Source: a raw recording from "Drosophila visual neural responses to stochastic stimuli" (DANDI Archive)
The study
The authors image neurons of the motion-detection circuit in the optic lobe of living fruit flies during visual stimulation. They alter ion channel expression in single cell types to ask how the timing of inputs to the direction-selective T4 and T5 cells sets speed tuning. Mi1 is an excitatory medulla input to T4.

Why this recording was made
It is one of many, from several flies, collected to compare Mi1 responses in manipulated and control flies. This female carries RNAi against the potassium channel slowpoke in Mi1 (Mi1_GC6f_sloRNAi). Mi1 neurons express GCaMP6f, which brightens as calcium rises. One fluorescence panel in greyscale; excitation 930 nm. The clip runs 0 to 59.69 s (195 frames, each averaging 4 raw frames, about 0.31 s apart), using the stated 13 Hz rate; the file's series header says 3 Hz, taken to be an error. It is an excerpt (raw frames 2897-3676 of 11577). Stimuli were used in the session, but what was shown during this clip, and when, is not stored. Scale not recorded. Stored frames appear already motion-corrected, so black margins or jumps may occur; stripes or uniform flicker are probably stray stimulus light. Lightly smoothed, fixed contrast, enlarged 2x; bleaching not corrected. The clip was not chosen for its content and may be uneventful.

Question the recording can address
Does the fluorescence of the Mi1 neurons change over this minute, and if so where, when and how quickly?

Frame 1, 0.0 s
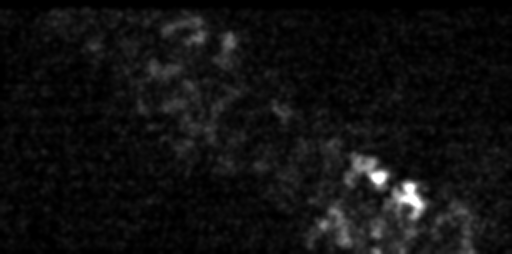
Mi1 neurons repeat once per column of the fly's medulla, each carrying signals from the outer layers, where the lamina neuron L1 contacts it, to layer M10, where its probably cholinergic synapses excite T4 dendrites (PMC5435463). In other work, L1 releases glutamate onto an inhibitory receptor, so brightening at a point in the eye relieves inhibition and Mi1's calcium rises; Mi1 is thus an ON cell. L1 is not the only route, because Mi1 keeps its ON response when its own glutamate-gated chloride channel is removed, and GABA inhibition elsewhere in the circuit also contributes (PMC6845231). T4 compares Mi1 with differently timed inputs to compute motion direction. Slowpoke is a calcium-activated potassium channel that normally helps repolarize membranes, so its knockdown probably changes the time course of Mi1's response. Here GCaMP6f reports calcium, which lags voltage and smooths it.

At this moment the Mi1 population is uneven: two neighbouring compact profiles, probably arbors or terminals of adjacent columns, are far brighter than the rest, while patchy, curled neurites beside them and in a more distant group are only faintly visible. The bright arbors may hold high calcium, but stronger reporter expression or a better fit to the focal plane would look the same. One frame cannot separate these; a rise and fall in the same arbor would point to calcium signalling.

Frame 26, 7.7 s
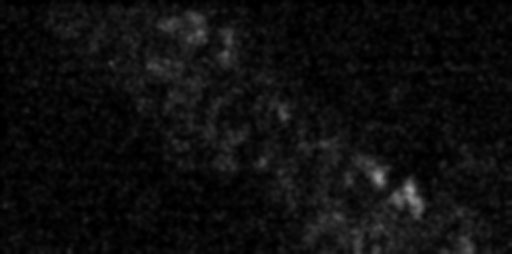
Calcium in the Mi1 arbors is rising and falling repeatedly, and the two ends of the array follow different schedules. For the first 2.5 s only the bright pair is active, swinging about twofold with peaks at 0.6 and 2.5 s while the distant group stays flat. From 2.8 s the distant group joins, in bursts near 3.1 and 4.0 s that build to its peak at 4.9 s, when the hooked arbor is about four times its early level and the small arbor between the groups is also strong. It halves within 0.3 s, holds a moderate level until 6.8 s, and has faded by 7.4 s, when the pair is also at its lowest.

The distant group's active period coincides with a change in the faint stray light behind the tissue: that light is even, with fine regular stripes, until about 2.7 s, then swings slowly in brightness from frame to frame. Its average hardly changes, so added light cannot explain the brighter arbors. Probably the visual stimulus began to vary slowly and Mi1 followed it as an ON cell. The pair's earlier swings lack such a match and may be spontaneous or driven elsewhere in the visual field. None of this timing can be assigned to slowpoke loss without controls.

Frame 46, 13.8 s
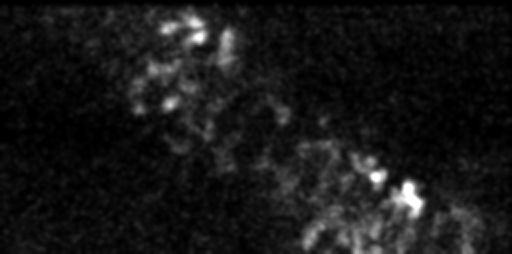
Calcium in the Mi1 population passes through a mostly quiet spell of about 5 s, then switches back to strong shared swings. Both groups rise modestly at 8.6 to 8.9 s and fall by 9.8 s. After that the distant group stays flat until 12.3 s, while the bright pair fluctuates alone, with its outer member clearly up at 12.0 s. At 12.6 to 12.9 s both groups brighten together, collapse within 0.3 s to a low at 13.2 s, and surge again by 13.8 s. The pair gains most in this last step and the hooked and elongated arbors gain strongly, but the small arbor between the groups hardly takes part, so the activation is less even than the one at 4.9 s.

The stray background light is steady and finely striped during the quiet spell and fluctuates slowly again from about 12.7 s. It is darkest in part of the field at 13.2 s, in the trough, and brighter at 13.8 s. Its swings are far smaller than those of the arbors, so they mark the stimulus rather than create the signal. Most likely a slowly changing light drives many columns together through the ON pathway, while the pair's activity in steady light has some other source.

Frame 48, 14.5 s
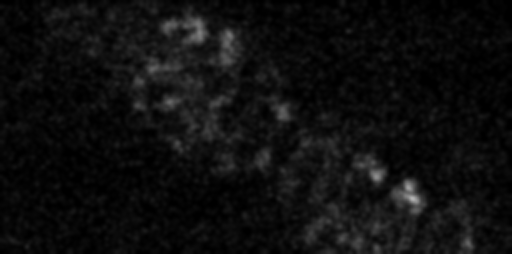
Calcium is falling across most of the Mi1 population within about 0.6 s, ending the widespread activation of 13.8 s. The bright pair and the neurites beneath it lose about a third of their signal by 14.2 s and more than half by 14.5 s. The hooked and elongated arbors of the distant group lag slightly, each losing about a fifth at 14.2 s and roughly half by 14.5 s, so the two neighbours fall much alike. The small arbor between the groups, which had gained little, changes least, which argues against a uniform loss of light, though not against a slight tilt in focus.

Probably the ON drive ended: the stray background light also dims a little over these frames, as a darkening stimulus would produce. When light dims, L1 would release more glutamate and inhibit Mi1 again, closing its calcium channels while pumps clear calcium. Mi1's own adaptation could add to this. GCaMP6f itself takes a few tenths of a second to decay, so voltage may have fallen faster. Slowpoke-depleted Mi1 can therefore still end a response quickly, but whether more slowly than normal needs controls.

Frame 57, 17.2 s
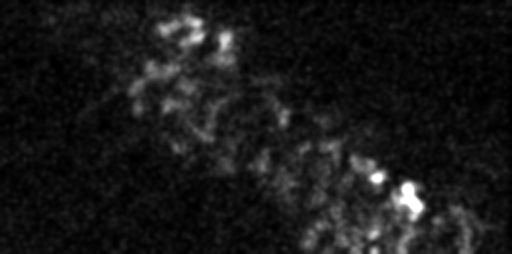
Calcium surges twice across the Mi1 population, at 15.1 s and again from 16.9 to 17.2 s, with a low spell of only about one second between them. At 15.1 s the hooked and elongated arbors double within 0.3 s, reaching or passing their 13.8 s level, and the pair, the curled neurites and the small arbor between the groups rise with them. The hooked arbor then fades steadily, while the elongated arbor and the pair make a second, smaller rise at 15.7 s. All are low from 16.0 to 16.6 s. From there both groups climb over about 0.6 s, the small arbor doubling with them, and the pair's outer member ends brighter than at any earlier moment.

The stray background light keeps fluctuating and is brighter at 16.9 to 17.2 s than at 16.6 s, so a brightening stimulus is the probable cause of the second rise. Easing inhibition would let Mi1 depolarize and open voltage-gated calcium channels; at its terminals, that would release acetylcholine onto T4. Columns are weighted differently each time, which local contrast, adaptation or a small focus shift could produce. Weakened slowpoke braking could enlarge such a rise, but this fly alone cannot show it.

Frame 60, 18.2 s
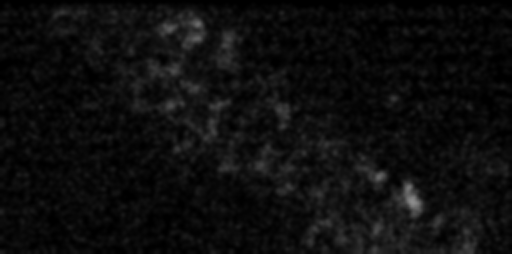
Mi1 calcium peaks and then drops across nearly all visible columns, so this surge, like the one at 13.8 s, is brief. The peak is not simultaneous. The bright pair is already at the display ceiling at 17.2 s, while the hooked and elongated arbors of the distant group and the looped neurites beneath it keep gaining until 17.5 s. All then fall steeply by 17.8 s and further by 18.2 s, leaving only the pair and the hooked arbor clearly visible; the small arbor between the groups loses proportionally less.

The stray background light loses its slow swings at about this time and returns to a steady, finely striped level without growing darker overall. Probably the slowly varying stimulus gave way to steady light, or to flicker too fast for Mi1 to follow, so ON drive ended, calcium entry stopped and clearance took over. A fall over about 0.6 s approaches GCaMP6f's own decay, so voltage may have dropped sooner, and clipping hides the pair's true peak. Without controls, this decay cannot reveal any slowing from slowpoke loss.

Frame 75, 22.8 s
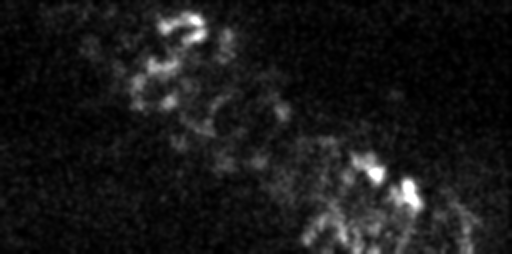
Mi1 calcium stays low for about four seconds, then surges across much of the population within a single 0.3 s step. From 18.2 to 22.5 s the distant group is flat and barely visible, while the bright pair still fluctuates, with small rises such as the one near 19.4 s. At 22.8 s the hooked arbor and the curled neurites below it jump three- to fourfold and both members of the pair reach the display ceiling. The elongated arbor and the small arbor between the groups gain less, roughly doubling.

The stray background light is steady and finely striped through the low spell and begins to swing slowly just as the surge starts, at about 22.7 s. It did the same near 2.7 and 12.7 s, when the distant group also became active. The long low spells are therefore not random gaps: the distant group is probably driven by a slowly varying light that recurs every ten seconds and lasts about five. The pair's smaller swings in between have another source. With one averaged frame spanning the rise, its true speed and any slowpoke effect remain hidden.

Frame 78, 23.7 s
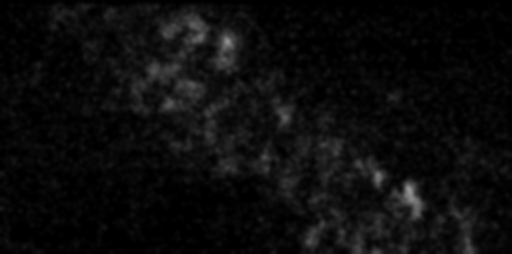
Calcium falls across most of the Mi1 population over about 0.9 s, ending this surge, while one column barely takes part. The bright pair mostly leaves the display ceiling by 23.1 s and keeps dimming, its member nearer the distant group ending weaker. The hooked arbor holds most of its signal at 23.1 s, then drops steeply to about a third of its peak by 23.7 s. The elongated arbor beside it, weak during the surge, dips at 23.1 s and creeps back to about its starting level. The small arbor between the groups loses about a quarter.

For the falling columns, ON drive probably ended and calcium was cleared, or Mi1 adapted. The stray background light reaches one of its darkest levels at 23.7 s, which fits a darkening stimulus. The elongated arbor's small recovery might mean a later light increment at its point in the eye, but a gain this small could also come from noise or a slight axial shift, since outlines are less distinct in the dim frames. The decay cannot be attributed to slowpoke loss.

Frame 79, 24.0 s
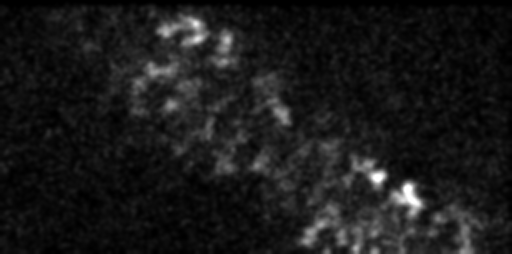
Calcium rebounds across nearly every visible Mi1 column within about 0.3 s. The bright pair more than doubles and both members reach the display ceiling. The hooked arbor, the curled neurites and the small arbor between the groups all about double, the neurites beneath the pair nearly triple, and the elongated arbor gains by about half. No structure is exchanged for another, so a change of focal plane alone explains this step poorly, although outlines become crisper as the signal returns.

The stray background light jumps in the same step from one of its darkest levels to one of its brightest. That is what an abrupt brightening of the stimulus would produce, and an ON cell should answer it with calcium entry as inhibition eases. The background change is much smaller than the gain in the arbors, so stray light adds little to the signal itself. One averaged frame spans both the light step and the response, so Mi1's delay, its true rise time and any slowpoke effect cannot be read from it.

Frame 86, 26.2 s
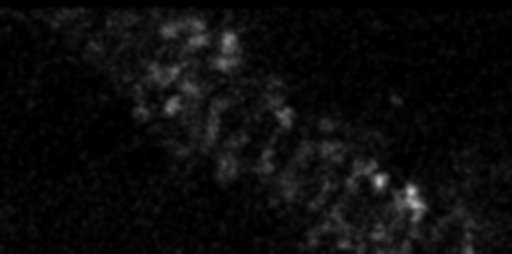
Mi1 calcium surges across almost every visible column by 24.3 s, the broadest activation yet, then falls by more than half in many columns to a trough at 24.9 s. The hooked and elongated arbors, curled neurites, small arbor between the groups and bright pair all gain together. A second rise follows: most columns recover by 25.2 s and hold through 25.5 s, then the pair returns to the display ceiling at 25.8 s and the elongated and small arbors strengthen sharply, while the hooked arbor barely changes. By 26.2 s nearly all have dropped by about half.

The stray background light is bright just before the 24.3 s peak, dark in part of the field at 24.9 s, bright again at 25.5 s, and dark across the field at 26.2 s. Calcium therefore tends to follow brightness with little delay, as rapidly changing ON drive would produce, with columns weighted differently each time. Because both major falls come with a darker background, a stimulus decrement explains them better than loss of focus. The first peak spans only about one averaged frame, too brief to resolve Mi1's kinetics or any slowpoke effect.

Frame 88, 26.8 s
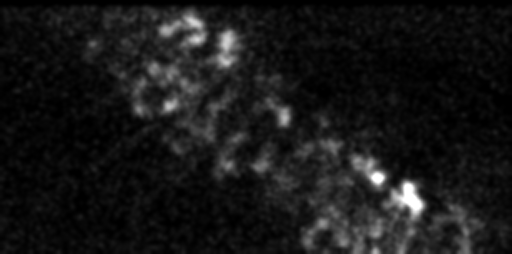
Mi1 calcium stays near its trough at 26.5 s, then surges across nearly every visible column within about 0.3 s. At 26.5 s the hooked arbor and the bright pair are about as weak as at 26.2 s, and only the elongated arbor has dimmed further. By 26.8 s both members of the pair reach the display ceiling, the hooked and elongated arbors more than double, and the curled neurites, the neurites beneath the pair and the small arbor between the groups roughly double with them.

Probably ON drive returned and relieved inhibition in many columns at once. The stray background light had already recovered from its dark level in the frame before the calcium rise, most strongly in the lower part of the field, so the order is light first and calcium within the next few tenths of a second. Focus may contribute, since outlines are blurred at 26.5 s and crisp at 26.8 s, but all columns gaining together favours calcium entry. Clipping in the pair and the single averaged step leave this rise uninformative about slowpoke loss.

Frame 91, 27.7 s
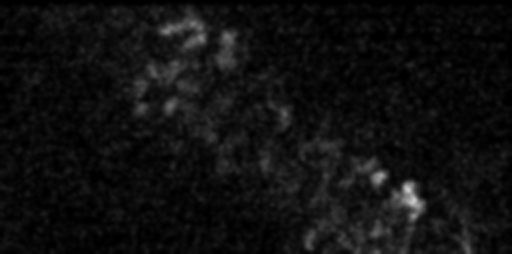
Calcium drains from the Mi1 population over about 0.9 s, ending another brief surge, but columns differ in when they fall. The hooked arbor, curled neurites and fine neurites beneath the pair lose most of their signal by 27.1 s. The elongated arbor dims less at first and falls further by 27.4 s, while the hooked arbor steadies. The small arbor between the groups, often steady before, fades throughout. In the bright pair, the member nearer the distant group declines progressively; its neighbour shrinks, partly regains signal at 27.4 s, then leaves the display ceiling by 27.7 s.

Probably ON drive ended, or Mi1 adapted, and calcium was cleared. The hooked arbor is dim yet still sharply outlined at 27.7 s, so focus loss alone explains this fall poorly, though a small axial shift could help create the differences between arbors. The pair's prolonged signal could reflect continuing drive or slow clearance, but clipping and its partial rebound prevent reading it as slowing from slowpoke loss.

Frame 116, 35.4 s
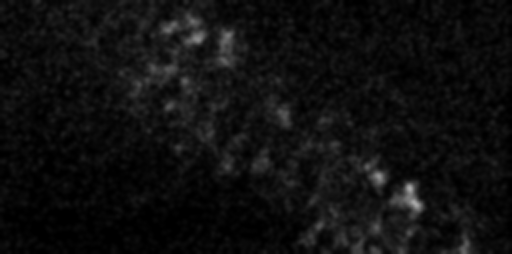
Calcium in the Mi1 population runs down to a deep trough, after which the two ends of the array separate for about four seconds. All columns are near their lowest at 28.3 to 28.6 s. The bright pair and the neurites beneath it then surge without the distant group: the outer member rises from near background to well above the display ceiling by 29.2 s, and further pair events follow at 30.8 and 32.3 s, each over within about a second, while the hooked and elongated arbors stay flat. At 32.9 to 33.5 s the pattern changes, and the distant group triples, peaking together with the pair. By 34.2 s the hooked arbor has halved and the elongated arbor has fallen by about a third. Both are low by 35.1 s, with a slight rise at 35.4 s.

The stray background light is steady and finely striped from about 27.7 to 32.7 s and fluctuates slowly again from 32.9 s, when it turns bright. The distant columns thus respond when light varies slowly, as ON drive predicts, whereas the pair also fires in apparently steady light. That activity may be spontaneous, or driven outside the light seen here. Neither pattern isolates a slowpoke effect.

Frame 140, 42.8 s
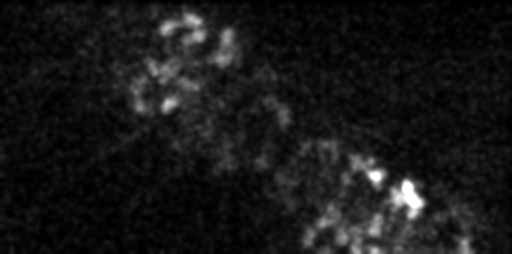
Mi1 calcium makes a modest shared rise, goes quiet in the distant group for about five seconds, then surges abruptly. Both groups and the neurites between them gain at 36.3 to 37.2 s and fall by 37.8 s; the bright pair continues down to a deep low at 38.5 s. While the distant group stays flat, the pair rises alone at 39.7 s to about four times that low and is down again by 40.3 s. At 41.5 s the elongated arbor doubles together with the pair for a single frame, but the hooked arbor does not. Everything is low at 42.5 s. By 42.8 s the hooked and elongated arbors and the curled neurites have tripled and the pair is at the display ceiling.

The final surge is therefore a step of 0.3 s or less, not a gradual build-up. It coincides with the stray background light changing from steady and finely striped to slowly fluctuating, again about ten seconds after the previous such change. Probably a slowly varying stimulus resumed and eased inhibition in many columns at once. The isolated events at 39.7 and 41.5 s need another explanation, such as spontaneous or local input. The pair's return to the ceiling argues against severe bleaching.

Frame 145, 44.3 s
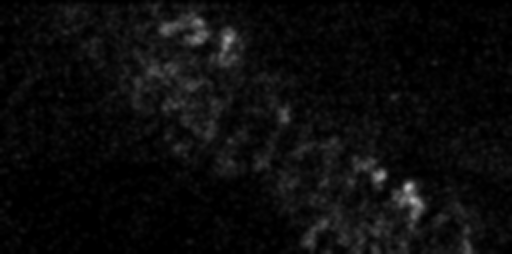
Mi1 calcium falls from this surge in steps, over about 1.5 s, rather than in the single 0.6 s drop that ended several earlier ones. By 43.1 s the bright pair and the neurites beneath it have lost much of their signal while the hooked arbor and curled neurites largely hold; these distant arbors dim slightly at 43.4 s. At 43.7 s both groups partly regain signal. The elongated arbor then stays raised through 44.0 s as the hooked arbor weakens, and by 44.3 s nearly every column drops, the pair leaving the display ceiling.

The stray background light is dark at 43.1 s, brighter at 43.4 s, and among its darkest at 44.3 s. The stepped decline with a partial rebound therefore probably reflects a flickering ON drive that dims, returns and dims again, before inhibition resumes. Slow calcium clearance alone would not rebound, so this longer decline is poor evidence for a slowpoke effect. The background falls far less than the arbors do, so lost stray light explains little of the last step, although some defocus of the curled neurites, whose ring-like outline is lost, may exaggerate it.

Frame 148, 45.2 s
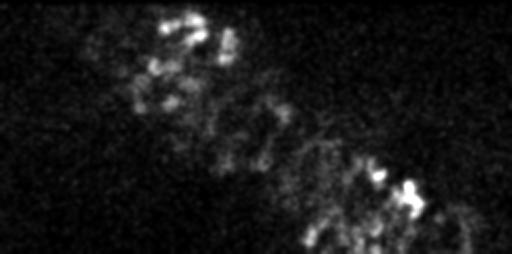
Mi1 calcium rests in a short trough, then surges across nearly every visible column, with most of the gain inside the last 0.3 s. At 44.6 s most columns are little changed from 44.3 s, apart from small losses in the elongated arbor and in the member of the bright pair nearer the distant group. By 44.9 s the hooked arbor and the pair begin to recover. At 45.2 s both members of the pair reach the display ceiling, and the hooked and elongated arbors, the curled neurites and those beneath the pair brighten steeply, the two distant arbors about doubling. The small arbor between the groups gains less, by just over half.

The stray background light is already bright at 44.9 s, one frame before the main calcium rise. Probably the stimulus brightened, easing inhibition in many columns together, and calcium entry followed within a few tenths of a second. Sharper outlines at 45.2 s mean focus may contribute, but the hooked arbor's recovery had begun before they sharpened. One averaged step still cannot time the rise or expose a slowpoke effect.

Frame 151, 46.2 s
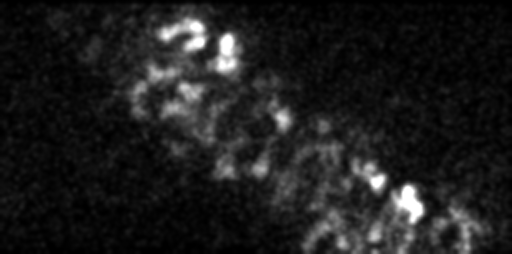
Mi1 calcium falls across most columns within about 0.6 s, though not to baseline, then surges again in the final 0.3 s, so two broad activations peak about a second apart. The hooked arbor and curled neurites dim through 45.8 s, while the elongated arbor loses less after 45.5 s and the small arbor between the groups already begins to regain signal. By 46.2 s the elongated arbor reaches the display ceiling, well above its 45.2 s level and its highest so far, and the small arbor gains strongly, as it did at 4.9 and 24.3 s. Its weak gains in other surges therefore do not reflect a fixed low responsiveness.

Probably ON drive lapsed and returned, with inhibition easing most at different columns this time; the stray background light is brightest at 45.8 s, one frame before the calcium peak. However, the arbors have shifted slightly, a ring of neurites beyond the bright pair emerges, and a bright tip beneath the pair does not recover. A changed focal plane could therefore explain part of this reweighting, though the near-global rise still favours calcium entry. Neither the rapid fall nor the single-step rise isolates a slowpoke effect.

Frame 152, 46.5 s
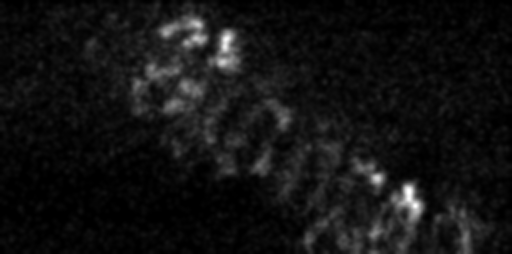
Calcium falls across nearly every visible Mi1 column within a single 0.3 s step, so the 46.2 s surge lasts only about as long as one averaged frame. The hooked and elongated arbors drop off the display ceiling, the elongated one remaining the brighter, and the curled neurites dim with them. Both members of the bright pair weaken, and the small arbor between the groups loses much of the signal it had just gained.

Probably ON drive lapsed, L1 inhibition resumed and calcium entry stopped. A drop this fast is close to GCaMP6f's own decay, so calcium may have fallen sooner than the signal. The small arbor's compact profile now extends into a thin, curved neurite, which suggests that the focal plane shifted there and exaggerated its loss. Elsewhere most outlines persist while dimming, favouring calcium decline over defocus alone. Clipping at the peak hides the true size of the fall, so any slowing from slowpoke loss cannot be measured.

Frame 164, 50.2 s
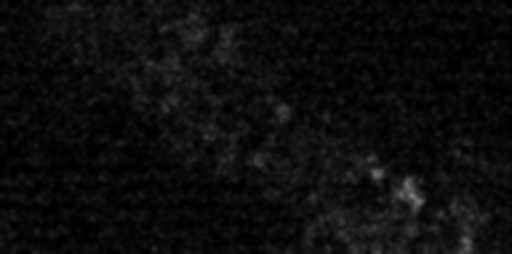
Mi1 calcium makes a partial rebound, then the distant group settles into a low spell of about two seconds. The distant arbors dim by 47.1 s, while the pair first rises briefly at 46.8 s. The hooked and elongated arbors, the curled neurites and the bright pair then recover together at 47.4 s, the hooked arbor returning to its 46.5 s level and the pair's outer member passing its own. The fall starts at once in the pair and is steepest between 47.7 and 48.0 s, and by 48.3 s the distant group is barely above background, where it stays through 50.2 s. The pair recovers alone at 48.9 to 49.2 s before fading again.

The end of the distant group's activity coincides with the stray background light losing its slow swings and becoming steady and finely striped, at about 47.7 s. Probably slowly varying ON drive stopped and calcium was cleared within about 0.6 s. Distant columns have fallen quiet at this point in each ten-second cycle, whereas the pair keeps making small rises. With no prolonged tail after 48.3 s, nothing here suggests slowed decay from slowpoke loss, but controls are needed.

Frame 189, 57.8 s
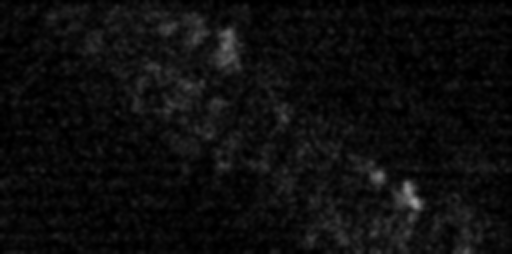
Mi1 calcium recovers first in the bright pair and then, about two seconds later, in the distant group. The pair brightens by 51.1 to 51.4 s, briefly touching the display ceiling, and again near 52.0 and 52.6 s, with an arc of neurites beside it, while the hooked and elongated arbors stay flat. At 53.5 s the hooked and elongated arbors, curled neurites and small arbor about double in one 0.3 s step, and the pair rises with them. The distant group then stays raised for about four seconds, the hooked arbor strongest at first and the elongated arbor from 55.1 s on. Both ends make a further shared rise at 56.3 s, dip at 56.9 s and recover partly at 57.5 s, before nearly all decline by 57.8 s, with the elongated arbor holding the most signal in its group.

The stray background light is steady and finely striped until about 52.7 s and then fluctuates slowly until about 57.7 s, so the distant group's activity again falls inside a period of slow light change. Probably ON drive reached it then, with weights differing between columns; this set of swings is weaker and follows the background less closely than earlier ones. The sustained level contains several separate responses, so it is not evidence of slow decay from slowpoke loss.

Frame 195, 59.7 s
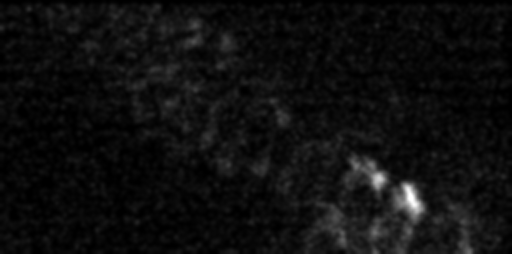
Mi1 calcium reaches a trough at 58.2 s, then rises in the columns around the bright pair while the distant group stays low. The pair recovers partly by 58.5 s and steeply by 58.8 s, along with the neurites beneath it. Both members dip at 59.1 s and regain signal by 59.4 s. At 59.7 s the outer member reaches the display ceiling, while the elongated arbor has faded further.

The stray background light is again steady and finely striped, so these pair events, like earlier ones in steady light, are probably spontaneous or driven outside the light seen here. The pair nearly matches the distant group at 58.2 s, so its usual lead reflects frequent activity at least as much as stronger expression. Tilt could contribute, but the same division has returned in every steady-light period.

Over the minute, the distant group was active almost only in the six five-second periods when the background light fluctuated slowly, starting every ten seconds from 2.7 s, while the pair was active in both. Individual rises and falls took about 0.3 to 0.9 s. The light record supports ON drive in the slow periods; without the stimulus itself and matched controls, slowpoke's role remains unresolved.

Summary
Mi1 neurons carry brightness-increase (ON) signals through each medulla column to T4. In other work, light reduces L1's glutamate release and relieves Mi1 of inhibition, though parallel GABA inhibition also helps create the ON response (PMC6845231). Here GCaMP6f shows Mi1 calcium rising and falling repeatedly for the whole minute.

The activity has a ten-second cycle. In the hooked and elongated arbors of the distant group, mean signal is about twice as high during five-second periods starting near 2.7, 12.7, 22.7, 32.7, 42.7 and 52.7 s as in the five seconds between. Within these periods both groups surge together, for example at 4.9, 13.8, 15.1, 17.5, 24.3, 26.8, 33.2, 45.2 and 46.2 s. In the intervening periods the distant group is nearly flat, while the bright pair still makes events of its own, notably at 0.6, 29.2, 30.8, 39.7 and 51.4 s.

The faint stray light behind the tissue shows the same cycle: slow brightness swings in the active periods, steady fine stripes in between, with nearly the same average. Probably a slowly varying stimulus alternated with steady, or very fast, light. Arbors kept nearly the same layout, and late returns to the display ceiling argue against severe bleaching.

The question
Largely answered for where and when. Fluorescence clearly changes across the visible array, and in the distant group mainly during the slow-light periods. There, population calcium correlates with background brightness in the same averaged frame and the next one (r about 0.5 at each), but not with the frame after it, and this disappears when light and calcium from different periods are paired. Calcium thus tends to follow brightening within about 0.3 s, as an ON cell should. The sixth period does not show the one-frame lag.

Several rises took one frame, about 0.3 s (22.5-22.8, 23.7-24.0, 26.5-26.8, 42.5-42.8 s), and falls took 0.3-1.5 s (46.2-46.5, 17.5-18.2, 42.8-44.3 s). True speed is unresolved, because averaging, GCaMP6f kinetics, clipping and possible small focus shifts limit it. The stray light is only an indirect stimulus record.

Five other recordings, three controls and two knockdowns, show the same ten-second background cycle. Calcium follows it clearly in one control and one knockdown fly and weakly or not at all in the other three. These few clips show no consistent genotype difference, so nothing here can be assigned to slowpoke loss.

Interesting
1. The bright pair is active in steady light while the distant group is not (29.2, 39.7, 51.4 s). The two ends correlate at about 0.8 in slow-light periods but 0.3 otherwise. This could be spontaneous activity, input from outside the stimulated field, or lateral input. Confidence in the difference is high, in its cause low. Receptive-field mapping and recordings in darkness would test it.

2. Relative activation changes between columns: the elongated arbor was far brighter at 46.2 s than at 45.2 s, while a tip beneath the pair did not recover. This could mean column-specific input or adaptation. Confidence is moderate to low, since the focal plane may have shifted. Fast volumetric imaging with a calcium-independent red marker would test it.

3. The brightest profiles line one margin of the labelled band, with fainter, sometimes ring-like neurites beside them (26.8, 45.2 s). Calcium could be concentrated in one layer or at terminals. The arrangement is clear, its cause uncertain, because expression or membrane density would look similar. A layer marker and ratiometric imaging would separate these.

